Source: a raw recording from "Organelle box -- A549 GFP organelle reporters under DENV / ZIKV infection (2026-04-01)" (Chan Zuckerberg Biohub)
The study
Live A549 human lung adenocarcinoma cells, each well carrying one GFP-tagged organelle marker (SEC61B, TOMM20, EEA1 or CLTA), were imaged in 3D on a spinning-disk confocal, either uninfected or infected with Dengue or Zika virus. The collection allows organelles and cell shape to be compared across these conditions.

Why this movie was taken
It is one field from uninfected control well A1, among 18 uninfected fields (wells A1, A2) with this marker. Left: GFP-SEC61B, marking the endoplasmic reticulum, as the archive's maximum projection, which may not span the whole cell depth. Right: label-free phase reconstructed from brightfield, one plane. There are 4 frames, at 0, 6, 12 and 18 h after the first; in the infected wells, filming began a few hours after virus was added. Scale 0.352 µm per pixel. GFP is reduced in size, shown with gamma 0.7 and fixed contrast; the brightest parts can saturate. Bleaching, drift and focus are uncorrected. Cells can move, divide or detach unseen between frames. Fields of one well may overlap. The field was not chosen for what it shows and may be uneventful.

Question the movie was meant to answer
Without virus, do the ER signal, cell shape and cell number change over 18 h, and if so, how?

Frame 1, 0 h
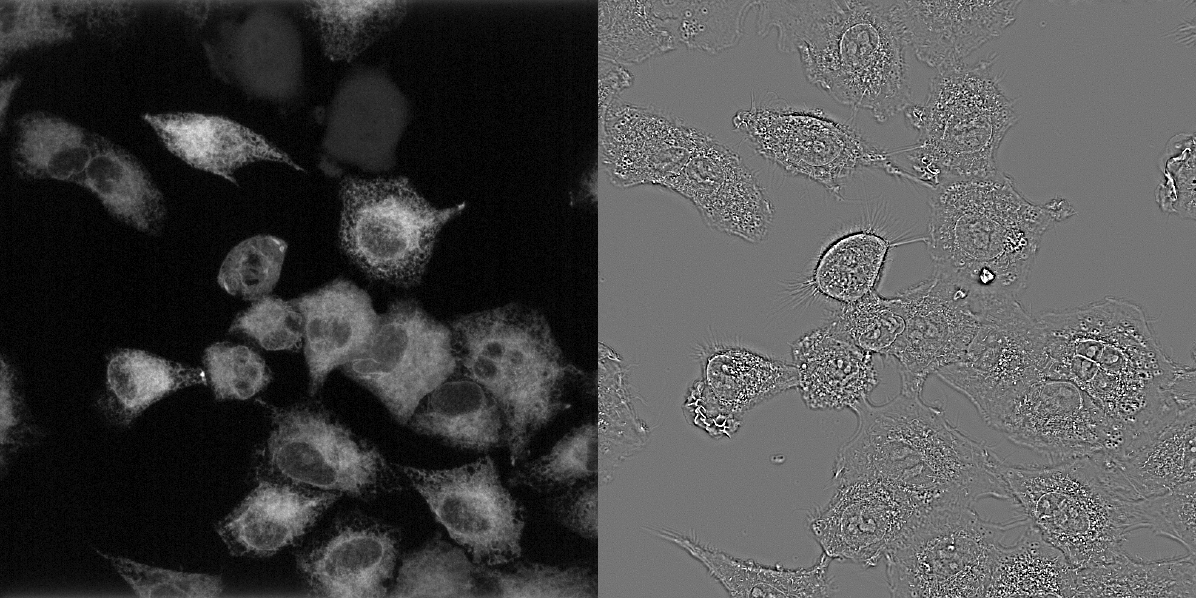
These A549 lung carcinoma cells carry GFP on SEC61B, a small tail-anchored subunit of the Sec61 channel through which new proteins enter the endoplasmic reticulum. The marker therefore traces the ER membrane, which is continuous with the nuclear envelope. Orthoflaviviruses such as dengue and Zika are known to remodel this membrane into replication sites, so these uninfected cells show how much ER, shape and number vary without virus.

At the start, most cells are spread and attached, some in a loose patch with open substrate around it. Their ER is dense around the nucleus and thins into a mesh at the flat edges, while nuclei appear as dark areas, many outlined by the nuclear envelope. Two cells near the top look healthy in phase but give only a faint, structureless signal, as strong over the nucleus as over the cytoplasm. An ER marker would leave the nucleus dark, so these cells probably carry little or no marker and may show only autofluorescence.

Several nuclei are lobed or divided into compartments, and one cell in the middle of the patch has a small envelope-bound compartment beside its main nucleus. Such irregularity thus exists here without infection. The elongated outline at the left holds two touching nuclei with ER spread away from them on both sides, so it may be a close pair of sisters or one binucleate cell. One compact cell has drawn in, leaving fine retraction fibres, and its ER surrounds irregular dark gaps. It may be in or near mitosis, but rounding from stress or weak adhesion is also possible.

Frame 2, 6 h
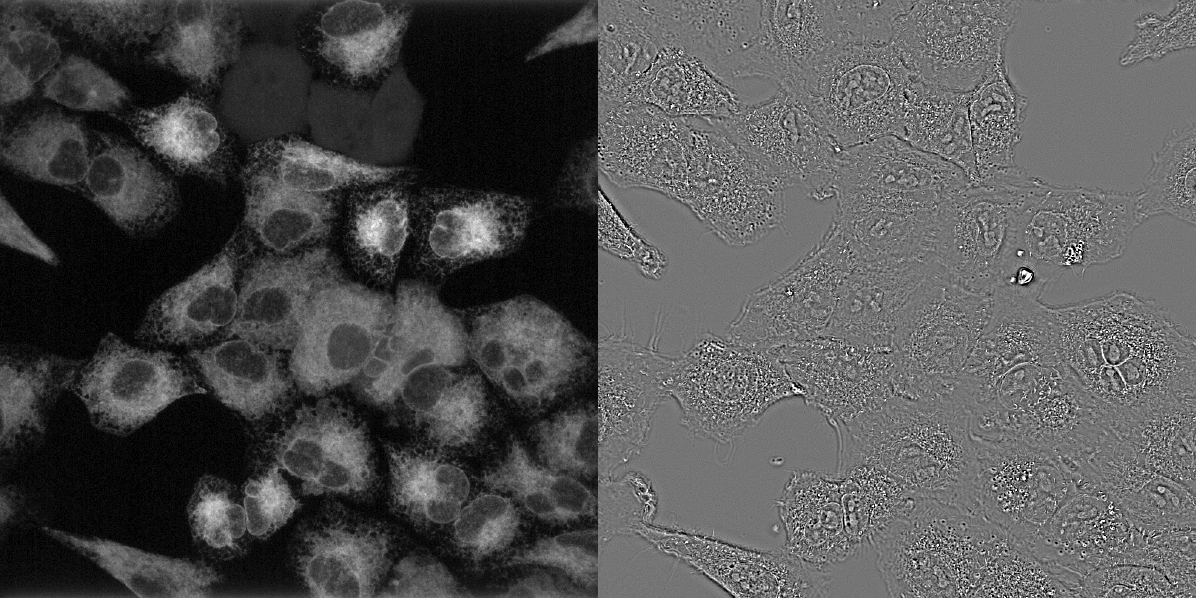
The population has grown and spread, and cells now cover roughly four fifths of the field instead of three fifths, closing gaps in the patch. The compact cell is gone; around its place, three cells (the compact one, a neighbour with a lobed nucleus and the bright spindle cell) have been replaced by five spread ones. Two of these may be its daughters, which would favour mitosis over stress, but six hours is too long to say which.

Close pairs elsewhere suggest more divisions. Just above the patch centre and near its lower left edge, single cells have given way to neighbours arranged as near mirror images, with nuclei facing each other and SEC61B densest on the far sides. In other dividing animal cells the ER concentrates around the spindle poles (PMC6713755), so recent sisters would look like this if that asymmetry persists. One of the two faint cells also seems to have divided, as a boundary now separates two equally faint cells where there was one. Migration probably adds cells too, as spindle-shaped ones have appeared at the field edges.

The ER keeps its perinuclear density and peripheral mesh. Lobed nuclei persist. Between two central cells, the single small envelope-bound compartment has become a cluster of about four, perhaps micronuclei or lobes of one nucleus, so apparent nuclear fragmentation is not specific to virus.

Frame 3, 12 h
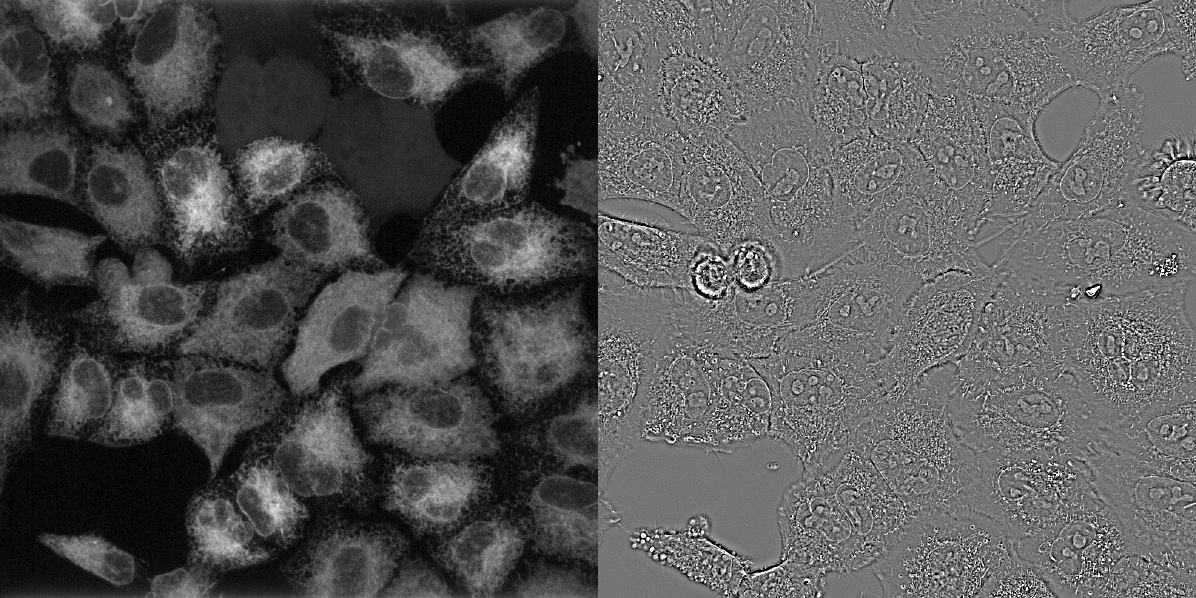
The culture keeps growing towards a continuous sheet, and cells now cover about nine tenths of the field, filling much of the open substrate. Division probably contributes. Beside the spindle-shaped cell that has come in from the left edge, two small rounded cells lie side by side, like a pair finishing cytokinesis, though paired dying cells could look similar. At the upper margin of the lower-left gap, two close cells stand where there was one, and one of them has a nucleus split into lobes. The two-nucleus outline at the left has parted into two separate cells, so it was, or has become, a pair.

The second faint cell also seems to have divided, as two nuclei now lie side by side where there was one large round nucleus. Both cells are equally dim, so the weak signal persists through division.

The likely sister pair above the patch centre has probably moved outward into the former gap; a cluster of dark granules carried by one sister helps to follow it. Both pairs seen earlier have flattened, their ER covering roughly 60% more area, although dense perinuclear ER remains and the lower-left pair stays together. This fits ER spreading outward as cells re-spread after mitosis.

The small envelope-bound compartments persist and now lie mostly in the right-hand central cell, favouring micronuclei or a fragmented nucleus there. At the right edge, a cell that was flat has rounded up and left retraction fibres or blebs, as before mitosis or under stress.

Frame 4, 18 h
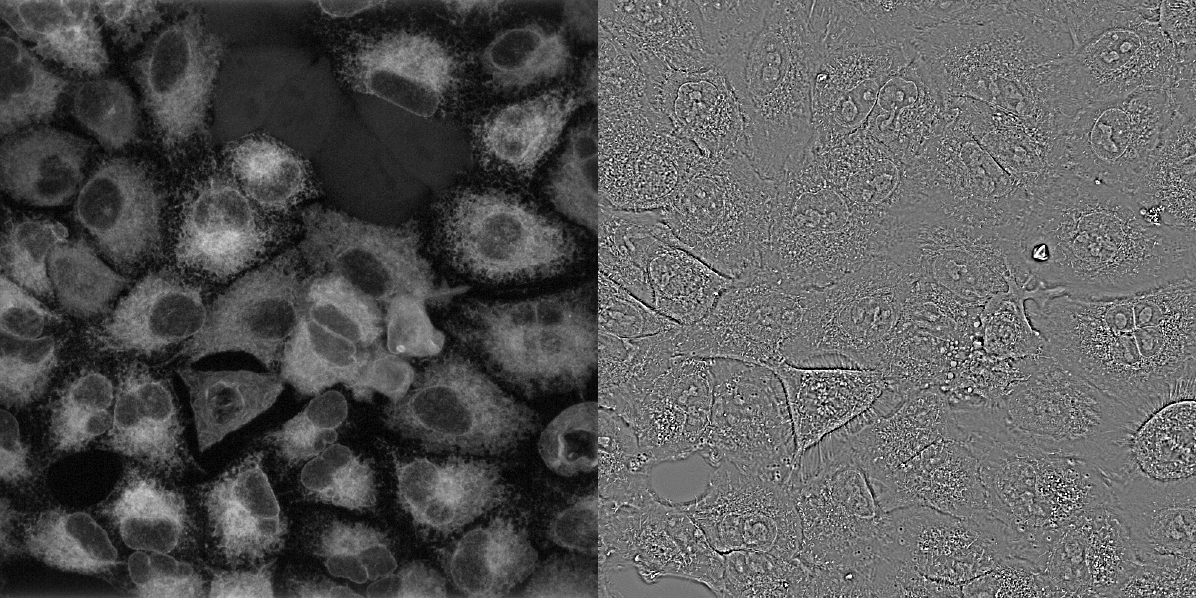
The culture has become nearly confluent: cells cover about 97% of the field, having closed the upper-right opening and shrunk the lower-left gap to small holes. Division probably continues. The left-hand central cell, which held one nucleus, has given way to two nuclei facing each other across a straight boundary, with SEC61B densest on the far sides, as in recent sisters; a binucleate cell is possible. The cell that had rounded at the right edge is gone from its place, and a flat cell with more than one nuclear profile lies there, which fits re-spreading after mitosis better than death.

The flat cell beside the lower-left gap has pulled into a taut triangle, leaving retraction fibres. Its smooth nuclear outline has given way to irregular dark areas crossed by SEC61B-lined membranes, probably early mitosis as the envelope breaks down. Another rounded cell at the right edge, with fibres and a dark C-shaped zone, may be mitotic too; stress remains possible for both.

Not every cell is thriving. Where the right-hand central cell held small envelope-bound compartments, smooth, bright rounded bodies and vesicles now lie, so it has probably collapsed and died, perhaps after faulty chromosome segregation. The left-hand rounded pair is gone; flat cells nearby fit re-spreading but do not prove it.

Most surviving cells keep dense perinuclear ER with a peripheral mesh, and the faint cells stay dim. Without virus, then, the population grows and crowds with no general ER reorganisation, while mitosis, lobed nuclei and occasional death produce strong local changes.

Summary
SEC61B sits in the ER membrane, which is continuous with the nuclear envelope, so it shows both the secretory network and nuclear outlines. At 0 h, spread A549 cells formed a loose patch, their ER dense around the nucleus and meshlike at the edges. A compact cell with retraction fibres may have been near mitosis; by 6 h, five spread cells stood where it and two neighbours had been. Close pairs at 6 h had ER concentrated on their far sides; by 12 h they had probably flattened and their ER covered more area. A rounded doublet at 12 h may have been finishing division. Both faint cells appear to have become pairs, one by 6 h and the other by 12 h, and the left-hand central cell probably divided by 18 h. By then, division, spreading and probably immigration had made the sheet nearly confluent. Two other cells then looked mitotic or stressed, and the right-hand central cell had probably died, leaving smooth, bright bodies. Six-hour gaps leave every lineage inferred.

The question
The movie answers much of it. Cell number rose from about 29 at 0 h to about 48 at 18 h, counted by eye and including cells cut by the edge, though division and migration cannot be separated. Cover estimated from phase texture rose from 59% to 78%, 92% and 97%; three other uninfected fields also filled steadily, to 80-93%. Cell shape changed with crowding: loose, sometimes elongated cells became packed neighbours, with rounded or contracted exceptions at 0, 12 and 18 h. ER organisation showed no general change, as most cells kept perinuclear density and a peripheral mesh. ER signal per labelled area hardly moved: its median fell about 5%, and by 0-13% in the other uninfected fields, small enough for bleaching, focus or flattening to explain. Saturation is negligible here. The spread between bright and typical ER stayed flat (90th percentile to median 1.95, then 1.94), whereas in one dengue field compared here it rose from 1.9 to 2.6 as compact perinuclear ER masses appeared, so the measure can detect such a change. Four control fields and one infected field cannot give rates.

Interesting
1. A right-hand cell had several nuclear compartments at every time point and seems not to have divided. It may be a polyploid cell that is arrested or cycling slowly. Confidence is moderate for persistence and low for arrest. DNA and lamin labels, a cell-cycle reporter and frames every 10 minutes would test this.

2. Both faint lineages stayed dim after apparent division, with signal as strong over the nucleus as over the cytoplasm. Faint cells in a field from another control well had nearly the same brightness. A uniform, similar level suggests autofluorescence of cells that have lost or never carried the tag rather than a graded low expression of an ER protein. Confidence is high for dimness and moderate for absence of tag. Sorting and regrowing dim cells, then sequencing the locus and comparing with parental A549 cells, would distinguish these.

3. The probable death arose where small envelope-bound compartments were present from 0 h, increased by 6 h and remained at 12 h. Micronuclei or failed chromosome segregation may have preceded death; in HeLa cells, micronucleated cells die more often than others (PMC7502055), but one association could be chance. Confidence is moderate for death and low for cause. Tracking many cells with histone and caspase reporters would show whether the same holds here.

